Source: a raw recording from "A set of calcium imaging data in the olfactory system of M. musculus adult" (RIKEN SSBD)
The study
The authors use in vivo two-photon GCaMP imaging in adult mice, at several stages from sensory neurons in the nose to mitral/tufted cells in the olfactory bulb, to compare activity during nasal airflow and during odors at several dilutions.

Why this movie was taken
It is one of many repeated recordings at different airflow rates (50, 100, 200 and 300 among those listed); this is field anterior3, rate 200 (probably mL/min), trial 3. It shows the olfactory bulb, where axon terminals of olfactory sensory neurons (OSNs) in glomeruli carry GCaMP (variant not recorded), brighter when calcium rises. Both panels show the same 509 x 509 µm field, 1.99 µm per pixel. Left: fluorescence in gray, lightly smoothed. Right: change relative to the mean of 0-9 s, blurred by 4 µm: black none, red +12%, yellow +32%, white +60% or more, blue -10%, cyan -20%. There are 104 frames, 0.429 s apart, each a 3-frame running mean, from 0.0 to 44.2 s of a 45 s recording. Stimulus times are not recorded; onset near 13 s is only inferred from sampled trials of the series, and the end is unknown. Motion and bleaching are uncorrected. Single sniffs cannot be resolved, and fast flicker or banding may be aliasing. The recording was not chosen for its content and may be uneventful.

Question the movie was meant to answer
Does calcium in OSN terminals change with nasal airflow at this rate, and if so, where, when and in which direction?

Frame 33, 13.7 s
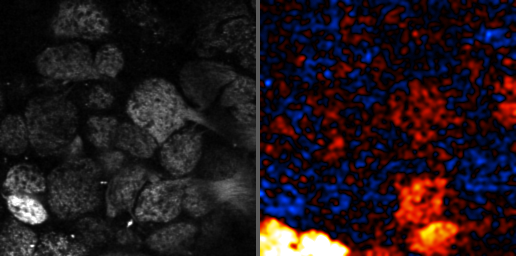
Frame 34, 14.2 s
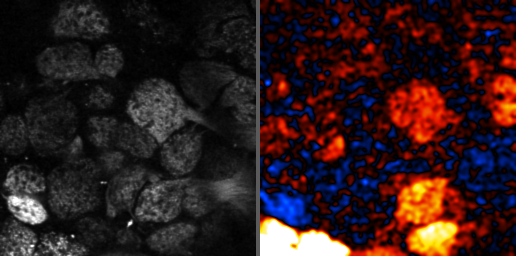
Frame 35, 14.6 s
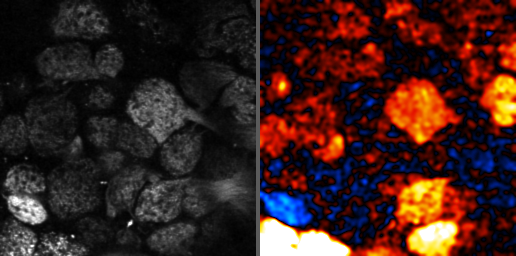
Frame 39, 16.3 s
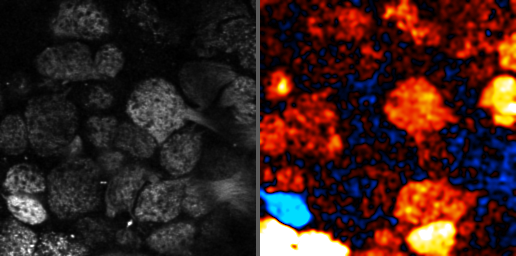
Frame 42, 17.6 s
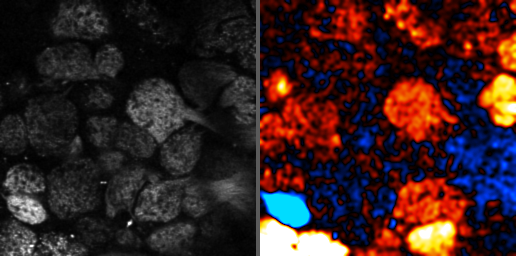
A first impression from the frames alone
The glomerulus brightest at rest loses calcium slowly and reversibly while neighbouring sensory terminals are excited. Seen: terminals fall from 13.7 s across the whole outline and pass the lower display limit by about 17.6 s. Raw-trace readings in the notes put the minimum near 37% below baseline at 22-23 s. The activated neighbours peak at 14.6-15.0 s, so the suppression deepens for about 7 s more. It starts to lift around the shared offset, reaches halfway near 28 s and ends without a clear overshoot. Inference: several seconds each way is slower than most activated glomeruli here lose signal, so indicator decay alone is unlikely. A receptor with high tonic firing may lose drive. Possible causes are airflow washing out a ligand already in the nose, an inhibitory trace odorant, or slow presynaptic inhibition. The summary reports that suppression at rate 50 outlasted most of the neighbours' rise, which weakens simple lateral inhibition.

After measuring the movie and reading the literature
Nasal airflow dims one bright smell-input glomerulus
When air flows through the mouse's nose, most responding smell-nerve endings in this view light up, but one cluster, the brightest at rest, dims by a fifth to two fifths during the flow and then recovers, in six of six recordings of this one field.

The cause could not be tested. There is no calcium-independent reference, no focus stack, no recording in the nose, no drug, no filtered-air or zero-flow movie and no second animal. What follows is one glomerulus in one field.

Seen. Most responding glomeruli brighten when air flows through the nose; the one brightest at rest dims. In never-clipped pixels it falls to -37.8% at 22.3 s, is half recovered at 27.9 s and ends within 2% of baseline. It dims in six of six movies and more deeply at higher rates: after correction for field drift, -22.5% at 50, -25.4% at 100, about -36% in three trials at 200 and -43.7% at 300. Rates 50, 100 and 300 have one trial each. No other region is suppressed in all six, although one glomerulus dips about 10% below baseline after an initial rise at 50 and 100.

Could the processing make it? Clipping, lateral shift, frame averaging and display scaling cannot. Field drift changes the size by up to about 6 points and is corrected. Axial motion is unlikely but not excluded: the texture correlation drops from about 0.97 to 0.84-0.94, so the dimming is not one clean scale factor.

Inferred. Loss of tonic drive from the nose is best supported, about 50%. A flow step scaled by rate fits better than either strong neighbour as the driver and predicts held-out rates better overall (summed error 0.40, against 0.49 and 0.89). Against this, the left neighbour predicts rates 50 and 100 slightly better. It stays about 49% above baseline to the end of flow at rate 50, so the first reader's argument that rate 50 weakens lateral inhibition holds only for the right neighbour. Lateral presynaptic inhibition stays at about 30%. Spared close neighbours, and evidence cited in PMC7335155 that GABA-B suppression is mostly intraglomerular, count against it. The slow time course is weak evidence, since a glomerulus rich in indicator may report calcium slowly, and brightness may reflect expression and not firing.

Known. Decreases in sensory axons are already reported: PMC7335155 mentions inhibitory responses in OSN glomeruli. The nearest paper I opened, PMC13116878, ties glomerular resting level to airflow and OSN firing, with small shifts either way in single glomeruli. A timed, rate-graded decrease to airflow in OSN axons is what remains, and the probable source, Iwata and colleagues 2017, was not readable and may show it. I call it a new case of a known kind.

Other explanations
1. Presynaptic (GABA-B/D2) inhibition driven by active neighbours, about 30%. For: the target touches the strongest responders; pairL stays about +49% to offset at rate 50 and, low-passed, predicts every held-out rate at R2 0.82-0.98. Before drift correction, pairL with one gain also beat a step with one gain (SSE 0.92 against 1.13), though that step had no dose term. Against: worse overall than the rate-scaled step; pairR fails at rate 50 (held-out R2 0.58); the whole-field signal fits poorly (R2 0.43-0.93); close neighbours, the upper and the grey glomerulus, show no matching fall; PMC7335155 cites evidence that GABA-B reduction is largely intraglomerular.

2. Direct effect of flow on firing (cooling, drying, pressure, CO2), about 10%. Rate-graded, but would have to be specific to one glomerulus here; not separable from wash-out.

3. Central state or neuromodulation, about 5%. Hard to fit with one glomerulus and lock to flow.

4. Optical cause (focus, blood absorption, clipping, display), about 5%. Lateral shift, clipping and field drift are excluded as sufficient. Axial motion is not directly excluded, and the texture change leaves it some room.

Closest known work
Nearest opened: PMC13116878 (passages read). Same: glomeruli differ in tonic level, which depends on OSN firing and nasal airflow; single glomeruli drifted slightly up or down during clean-air (300 mL/min) and odour manipulations. Differs: slow ratio maps with mixed cell labelling. Left as new: a timed, reversible, rate-graded fall in OSN axons, in 1 glomerulus.

PMC7335155 (passages read): notes inhibitory responses are more easily detected in OSN glomeruli than in OSN somata. Same sign and compartment; odours, not airflow.

PMC6597857 (passages read): clean-air inhalation suppresses some mitral and superficial tufted cells. Output cells, not OSN axons.

PMC3027679 (passages read): nasal flow rate alters rat bulb output, with deodorised-air controls. No OSN imaging.

PMC9352350 (passages read): the words searched found no suppression of OSN input.

Not opened: Inagaki, Iwata, Iwamoto and Imai 2020, 'Widespread inhibition, antagonism, and synergy in mouse olfactory sensory neurons in vivo', known from citations; by its title probably the closest in kind.

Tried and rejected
- Clipping: clipped and unclipped pixels fall alike (-34.5% and -37.8%); clipping only shrinks the fall.
- Lateral shift: under 1% effect for 0.5 px.
- Field drift or bleaching: varies in sign between trials; after correction the three rate-200 trials agree within 2 points.
- Display or averaging: the dF/F colour panel clips at -20% and the 3-frame mean blurs onset by about half a second, but neither makes a 10 s, one-glomerulus fall; I measured the gray panel. The decoded movie is the only version available; raw files were not seen.
- A second glomerulus suppressed in all six: none beyond -7%. A mid-bottom glomerulus first rises, then goes about 10% below baseline at rates 50 and 100 but stays above it at 200 and 300 during flow. Suppression below baseline is therefore not unique to the target at low rates; this looks like adaptation, untested.
- Source paper: not in the readable collection.

